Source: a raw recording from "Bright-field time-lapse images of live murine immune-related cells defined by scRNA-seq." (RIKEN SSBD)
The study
Single live mouse cells were filmed in bright field, then isolated by an automated cell picker and profiled by single-cell RNA sequencing, which gave each cell its type. One set covers three cell lines (T cell, leukemia, hematopoietic progenitor); the other covers primary peripheral blood mononuclear cells (CD4+ T, CD8+ T and B cells).

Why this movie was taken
It is one of many recordings in a collection pairing label-free images with sequencing-defined cell types, and was not chosen for any event. It follows one primary B cell, typed after imaging. Greyscale transmitted light, Nikon Ti2-E inverted microscope, 20x objective, one focal plane; there is no reporter, and brightness is optical contrast that depends on focus. 30 frames, 1 min apart, 0 to 29 min. The field is a 32 x 32 µm crop, enlarged 4x (0.08 µm per pixel as shown; original 0.32 µm) with fixed contrast; enlargement adds no detail. The crop appears re-centred on the cell in each frame (inferred), so travel across the dish cannot be read. Any other cell in view is of unknown type. No treatment, stimulus or control is recorded; medium, temperature and substrate are unknown.

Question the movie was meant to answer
What do the outline, size, internal texture and optical contrast of this cell look like over 29 min, and do any of them change?

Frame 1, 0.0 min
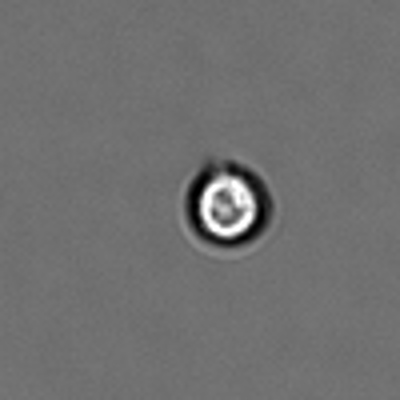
A resting B cell circulates as a small, nearly spherical lymphocyte. Its nucleus, packed with condensed chromatin, fills most of the volume, leaving a thin shell of cytoplasm with a few mitochondria. Beneath the plasma membrane, cortical actin, tethered by ERM proteins and tensed by myosin II, keeps such cells round and supports short microvilli. In other work, chemokine or antigen signals loosen that cortex, and the cell polarises, crawls or spreads. No stimulus is recorded here, so the movie probes what an isolated primary B cell does on its own over half an hour, before sequencing gives its identity.

At the start this cell is compact and unpolarised, with no leading lamella or trailing uropod. Its dark border spans about 7 µm, which fits a small, unactivated lymphocyte, although defocus makes the true edge uncertain. The smooth, closed contour over most of the circumference suggests an intact membrane under even cortical tension. One place breaks that symmetry: a small nub interrupts the border, perhaps a short protrusion, a small bleb or attached material. The mottled interior probably combines chromatin and organelles with lens-like refraction by the round cell, so nuclear structure cannot be read from it. One frame cannot establish viability or adhesion.

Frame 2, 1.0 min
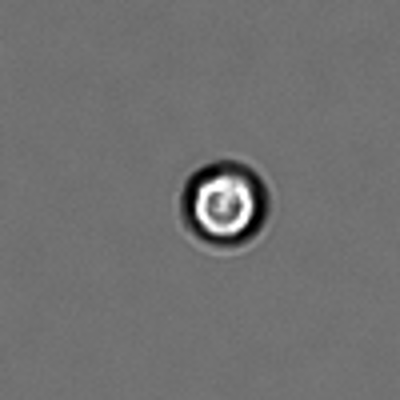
The B cell has lost its one surface irregularity within a minute: the nub is gone and the border now runs closed around an almost circular cell. A short protrusion or bleb probably retracted. In other cells, actin reassembles under a bleb membrane and myosin II pulls it back within about one to two minutes (PMC4632591), and thin actin protrusions can retract as fast, so the timing fits either. The cell may instead have rolled, carrying the nub above or below the focal plane, or shed attached material. The mottled interior is also rearranged, which would fit rolling, organelle movement or a slight focus change.

The cell keeps its width of about 7 µm, so there is no sign of swelling, shrinkage or spreading. It still has no leading edge or uropod, and this brief local change gives no evidence of polarisation. Because a rolling cell can hide a lasting structure, the nub's loss from view does not by itself show that it was short-lived.

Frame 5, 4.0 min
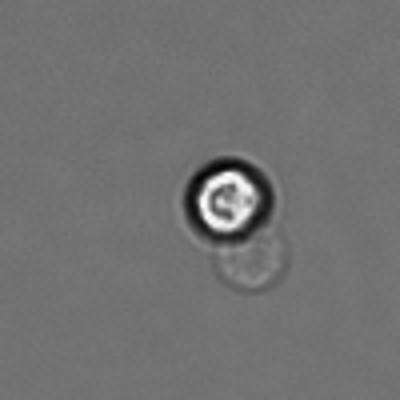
The B cell itself is still a round, unpolarised lymphocyte about 7 µm wide, and the pale disc now against one side is most likely a faint second image of the same cell, not something the cell made. The disc is roughly 6 µm wide, with a thin rim and a faint granular texture over its whole face, as a second view of a lymphocyte would have. The empty background has also become about 17% less grainy than at the start, as happens when two exposures are blended, probably from different focal planes or moments.

Other readings fit less well. A blister of this size would need much added water and membrane, yet the cell has not changed width, and a drifting pale cell or erythrocyte ghost would not smooth the background far from it. A real neighbour cannot be excluded from one frame. The cell's interior has rearranged again, which fits rolling. Nothing here shows blebbing, injury or death.

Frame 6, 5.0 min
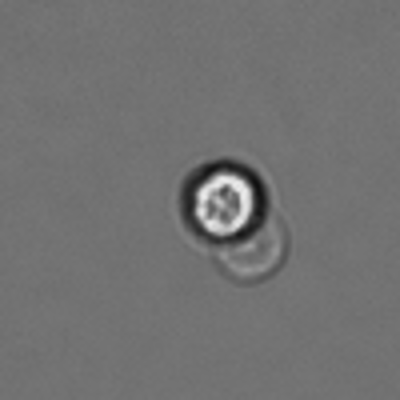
The B cell keeps its round shape and its width of about 7 µm while the faint second image beside it strengthens. The two outlines now lie about 4 µm apart, nearly 1 µm closer than a minute ago, yet each keeps its own size. A bleb being drawn back by actin and myosin would shrink as its contents returned to the cell, so retraction does not explain this.

The cell's main outline has weakened while its dark rim keeps the same radius and profile. Defocus would normally alter that ring pattern, so a growing share of a second exposure fits better; the background has also become smoother still. If both outlines are the same cell, their changed spacing means either that the cell moved a different distance between the two exposures or that the exposures are aligned differently. The first would fit a resting lymphocyte that is not firmly attached. The interior texture has rearranged again, consistent with tumbling, and there is no lamella, uropod or volume change.

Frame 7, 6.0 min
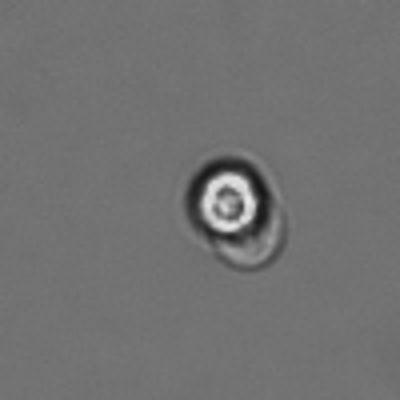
The B cell remains a compact sphere, and its two superimposed images have simply come to overlap more, with their centres now about 3 µm apart. Their combined outline has shortened by roughly another 0.9 µm, but neither outline has shrunk: the main one is still about 7 µm wide and the paler one about 6 µm. The narrowing and ragged border at the junction are what two added images of a dark rim would produce, so they do not show a lamella being pulled in or a cell body moving into one.

The empty background is now nearly a third less grainy than at the start, which strengthens the double-exposure reading. For the cell, this means that no change of shape is established. If the varying spacing reflects real displacement between exposures, the lymphocyte is shifting by micrometres without any visible front, as a loosely held or passively jostled cell might. The interior has simplified to a small dark ring around a paler centre, probably because the cell tumbled or refraction through it changed.

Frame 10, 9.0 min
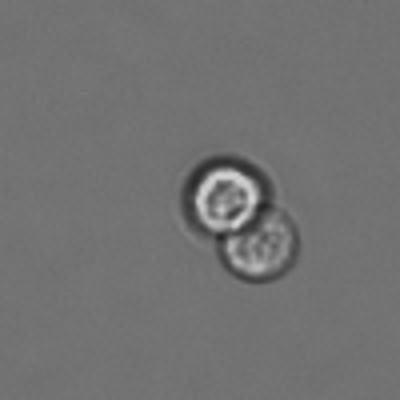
The B cell now looks like half of a doublet, but both halves are most likely the same round lymphocyte recorded twice. The paler outline was hidden within the main one at 7 min, partly emerged at 8 min and by 9 min forms a nearly full circle about 6.5 µm wide, with its own rim and granular interior. The main outline has faded to a little over half its starting strength with its ring pattern unchanged, as the paler one has gained. Background grain is about a third below its starting level, close to the 29% drop expected from averaging two equal exposures. Another recording from the same plate, of a T cell, develops a second outline over the same minutes, which also argues for the imaging.

The coarse dark ring of one view and the fine granules of the other would then be one cell at two focal depths. The centres were about 2 µm apart at 7 min, 3 µm at 8 min and just over 4 µm at 9 min. That variation could be real drift of a weakly attached cell or uneven alignment. Adhesion to a partner, synapse formation or stacking cannot be inferred.

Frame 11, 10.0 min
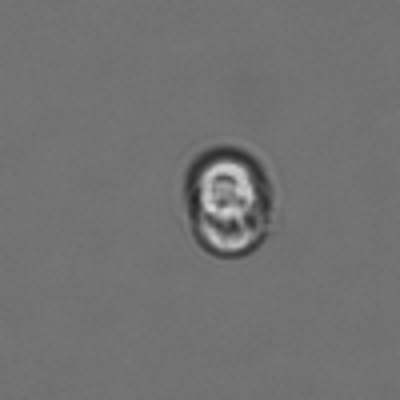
The B cell shows no new behaviour here; its two images overlap more deeply and are now about equally strong. The combined outline is about 9 µm long and 7 µm wide, which puts the centres only 2 to 2.5 µm apart, against just over 4 µm a minute ago, and the line between them has turned by roughly 30 degrees.

For two real cells this would mean one climbing nearly on top of the other within a minute, against gravity. For one cell seen twice it needs only a different displacement between the two exposures, so no lifting force, adhesion or crawling has to be invoked. Thermal motion alone could move a free 7 µm cell by a micrometre or two in a minute, if the exposures are that far apart; stage jitter or flow would also do. The arcs and dark patches in the overlap are the sum of the two images, so they do not show fusion or engulfment. Neither view of the cell has a leading edge or uropod, so it remains unpolarised.

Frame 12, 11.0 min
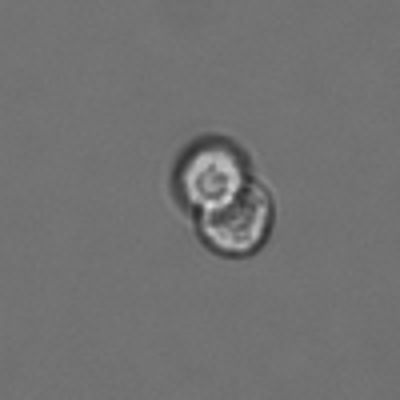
The B cell's two images have separated again, to about 3.7 µm, and each still shows a round lymphocyte about 6.5 to 7 µm wide. The clefts at the junction are where two circular outlines cross, not a cell-cell contact. One view shows smooth refractive rings and the other a sharper rim with granular interior, as one cell would look at two focal depths.

The ring-like view has faded to just under half its starting strength and the granular one now matches it or slightly exceeds it, so the record is passing gradually from one view to the other. That removes the need for something to prop a tilted pair off the dish. It also makes it unlikely that the cell's border thinned or its cytoplasm became granular: what changes is mainly which view dominates. The granular outline is slightly angular, which could be mild cortical deformation or an effect of the overlap. There is no lamella or uropod, and the changing offset cannot separate passive drift from imperfect alignment.

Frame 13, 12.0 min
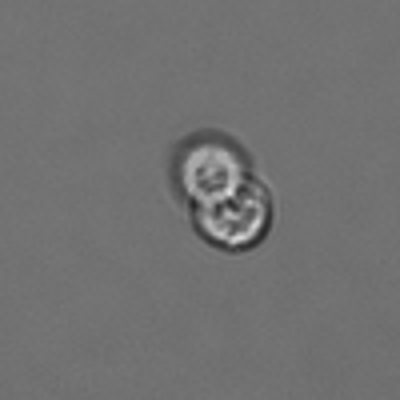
The B cell has not visibly changed in the last minute: its two images keep nearly the same spacing, a little under 4 µm, along the same axis. A cell that sat still relative to the dish, or two exposures with the same offset as before, would both give this. It does not show that a pair of cells is propped up or adhering.

The ring-like view is fainter again, at about 40% of its starting strength, while the granular view has stronger contrast. Its rim keeps nearly the same radial pattern as it fades, so the cell has probably neither swollen nor moved steadily out of focus; the blend now favours the other exposure. In the stronger view the cell is round and about 6.5 µm wide, without the angular edge seen a minute ago, so that hint of deformation was either brief or due to overlap. The dark patches near the junction could be chromatin, organelles or surface folds added to the other image, and they do not show a synapse. The cell has no clear lamella or uropod.

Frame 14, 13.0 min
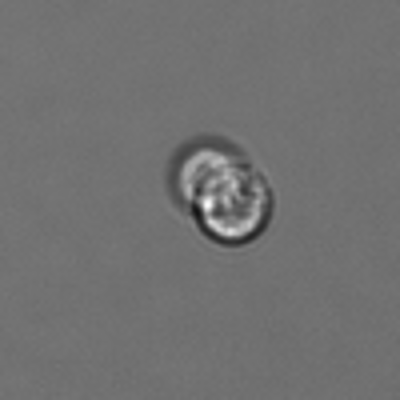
The B cell stays round while its two images draw closer, to about 3 µm, with their axis turning by about 10 degrees. Because both outlines keep their widths, the shorter combined shape does not mean that the cell contracted, flattened or slid over a partner. A small change in how far the cell moved between exposures, or in their alignment, is enough.

The granular view now clearly dominates, with the ring-like one below 40% of its first strength. In the stronger view the cell's edge is smooth and closed, which fits an intact membrane over an evenly tensed cortex, and it shows no leading lamella or uropod. The bright spot at the junction and the swirled texture lie where the images overlap, so they probably arise from adding them, and do not report granule transport or synapse formation. Repeated opening and closing along one general direction would suit a shared drift direction with random jitter, as expected of an unattached cell, but a variable alignment error could look the same.

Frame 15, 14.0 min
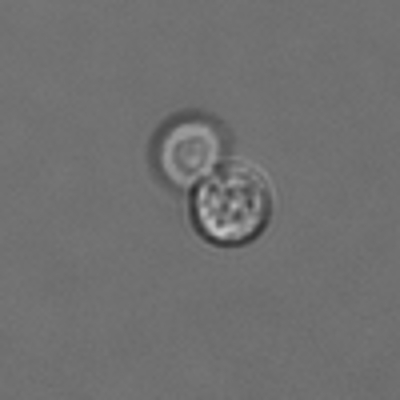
The B cell's two images are at their widest spacing so far, about 5 µm between centres, and with so little overlap the cell can be read more cleanly in each. Both show a single round, unpolarised lymphocyte of 6.5 to 7 µm. The granular view shows dark spots spread across the cell, which could be chromatin, organelles or surface folds; the ring-like view shows a smooth ring around a paler centre.

The ring-like view is down to about a quarter of its starting strength, yet its rings have the same radii and sharpness as at the start. That is the pattern of a fading exposure, and argues against a partner cell rising out of focus, which should change ring size. The jump of about 2 µm in spacing within a minute is within reach of thermal motion or gentle flow for an unattached cell, and needs no crawling. The granular cell's border is thinner on the side beside the junction, perhaps from tilt, off-axis light or the other image; no lamella has formed.

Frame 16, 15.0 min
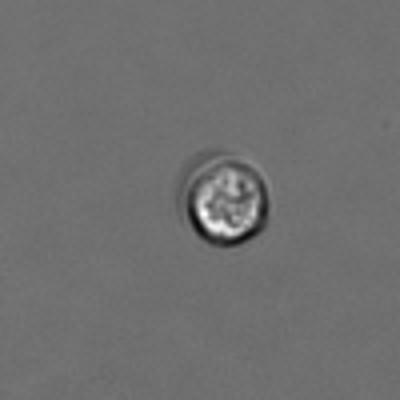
The B cell is now seen almost entirely in its granular view, as a round lymphocyte about 6.5 µm wide. All that shows of the other image is a faint crescent along one side, implying an offset of only 1 to 2 µm, down from about 5 µm a minute ago. No vertical stacking of two cells is needed: a weak second image lying nearly on top of the first leaves just such a crescent.

Background grain has nearly returned to its starting level, so the blend is close to a single exposure again and the cell's own features are becoming more trustworthy. Its spots have become a folded band beneath brighter margins, which fits tumbling: thermal motion alone could turn a free sphere this size by tens of degrees in a minute. Organelle movement and the faint remaining overlap could contribute. A slightly flattened border far from the crescent may be a brief cortical deformation, but the cell shows no lamella, uropod or swelling that would indicate polarisation, spreading or loss of volume control.

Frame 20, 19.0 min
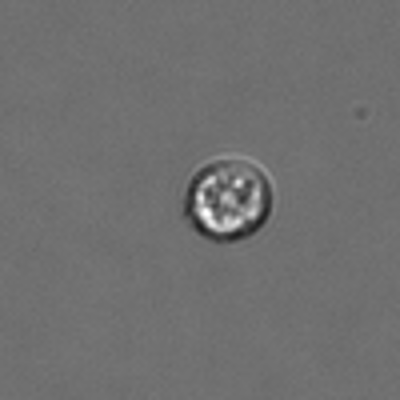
The B cell again appears as a single round cell, and it is most likely the one present from the start. A last trace of the second image remained at 16 min, a ring more than 4 µm away at about a tenth of its original strength; from 17 min it was gone, and background grain is back near its starting level. The sequence fits one exposure fading out, and gives no evidence that a neighbour detached or swam off.

The cell is about 6.5 to 7 µm wide, without swelling or polarisation. Its border is thinner and its interior more granular than at the start, which probably reflects a different focal plane and not remodelling of chromatin or cytoplasm. The spots still rearrange from minute to minute, consistent with a loosely held cell tumbling or with small focus changes. A submicrometre nub now breaks the rim. As at the start, a short actin protrusion, a small bleb, or an attached fragment carried into view by rotation would fit; one frame cannot separate them.

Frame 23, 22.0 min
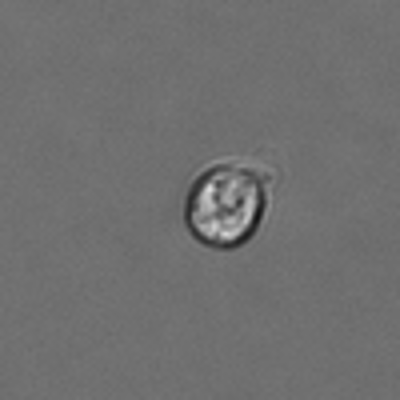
The B cell probably extended a thin protrusion in the last minute, and its body is more clearly elongated than in any recent frame. It lost the nub by 20 min and stayed nearly round through 21 min, then became a mild oval, roughly 7 by 6 µm, with faint, uneven material reaching about 1 to 2 µm beyond the end of its long axis. A lamella or ruffle would fit: branched actin can push out a thin sheet this fast while the cortex loosens locally, and resting B cells in other work form membrane ruffles constitutively (PMC11502673). The cell shows no clear uropod, so this is at most early polarisation.

A small bleb, shed membrane or attached debris would also fit, and rotation could make a slightly uneven cell look oval. Another unstimulated B cell in this collection also elongates toward faint material at one end for single frames, so such episodes need no recorded stimulus. The background is as grainy as in a single exposure and no second outline is present, so overlap does not explain the material. The cell shows no bulk swelling.

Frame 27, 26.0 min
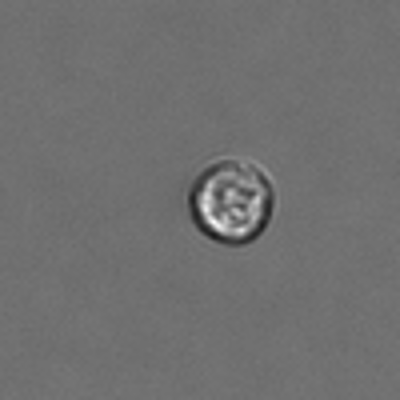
The B cell did not sustain its possible polarisation: within a minute it was round again and the faint material beyond its edge was gone. A lamella could retract that fast as its actin disassembles, but small blebs, shed membrane or rotation out of view still fit. The cell became mildly oval again at 24 min with no visible protrusion, so elongation need not mark a leading edge; brief cortical deformation or rolling of an uneven cell would explain both.

At 25 min a submicrometre nub appeared roughly 90 degrees around the rim from the earlier material, and it was gone by 26 min. The small gap in the border at 26 min lies on the side where the rim has been palest in nearly every recent frame, so it is probably optical and not a new surface event. Short-lived irregularities at separate sites argue against a stable front, and suggest local actin protrusion or blebbing, or one attached structure carried round by rotation. The cell remains about 7 µm wide, with no bulk swelling or shrinkage, and appears as a single outline.

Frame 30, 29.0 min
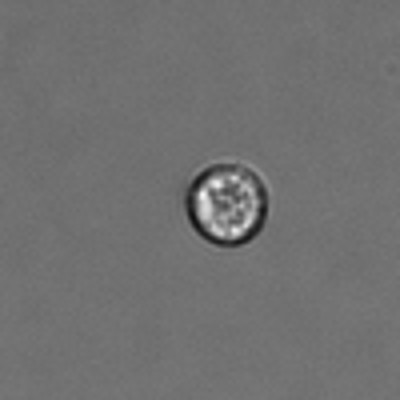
The B cell ends the recording as it began, round and unpolarised, after one more brief disturbance at its surface. At 27 min a shallow, pale bulge about 2 µm wide rose roughly half a micrometre beyond its rim, and by 28 min it was gone. A small bleb pulled back by the cortex would fit its rounded shape and timing, since bleb retraction takes about one to two minutes in other cells (PMC4632591), but so would a short actin ruffle, or attached material rotating out of view. The rim's pallor on one side at 28 min is probably optical, because a bright outer fringe has stayed on that side in every recent frame.

The cell stays 6.5 to 7 µm wide with a closed border, which argues against net swelling, shrinkage or lasting blebbing, though it does not prove viability. Its interior still reshuffles between most minutes, consistent with tumbling or refocusing of a weakly attached cell. The thinner border and granular interior, compared with the start, most likely reflect a different focal plane, so the same B cell has probably been in view throughout.

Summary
A resting lymphocyte keeps its round shape by balancing an intact membrane against a tense actin-myosin cortex, and polarises when that cortex is locally loosened. Here one round, unpolarised cell about 7 µm wide lost a small nub within a minute. From 4 to 16 min a second round outline lay 1 to 5 µm from the first. It is most likely a second image of the same cell, not a bleb, lamella or neighbour. The first outline faded steadily, keeping its ring pattern, while the second strengthened; background grain fell by about a third by 9 to 10 min, as averaging two exposures would give, then recovered by 17 min. A T-cell recording from the same plate shows a similar fade.

From 17 min one outline remained. The cell showed a small nub at 19 min, a mild elongation with faint material at one end at 22 min, a nub at 25 min and a shallow bulge at 27 min. Each was gone within a minute, and the cell ended round.

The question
The movie answers this largely. The cell is round to mildly oval and about 6.5 to 7 µm wide, with no sustained swelling, spreading or polarisation (0, 29 min). The apparent doublet (4 to 16 min) is probably a composite, so it gives no evidence of contact, stacking or motility. Real outline changes are small and brief (0, 19, 22, 25, 27 min).

Texture and contrast differ between start and end: a thick dark border with a bright ring around a small mottled centre gives way to a thinner border and granular interior. The two views coexist as one fades into the other, so this most likely reflects two focal planes and not remodelling of the cell. Texture also reshuffles within each view from minute to minute, which tumbling or small focus changes could explain.

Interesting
First, the doublet is probably an imaging composite. I am confident that two exposures are blended, and fairly confident that both show one cell; which planes or moments were combined is a guess. The unprocessed frames and focal series would settle it. It matters because shape or texture measurements from these minutes would mix two views, and because the sequence label then still applies to one cell.

Second, the spacing of the two images varied from minute to minute, broadly along one direction. A weakly attached lymphocyte drifting and jostling between exposures would do this, but so would uneven alignment. Confidence is low. Fixed marks on the dish, or beads beside the cell, would separate them.

Third, small irregularities came and went within about a minute, most clearly at 22 and 27 min. Resting B cells in other work ruffle constitutively (PMC11502673), so brief actin ruffles are plausible; blebs or rotating attached material remain possible. I am fairly sure the outline changed, but unsure of the cause. Membrane and F-actin reporters at seconds per frame, with a viability dye, would test whether actin fills the protrusion from the start or returns only after membrane detaches.

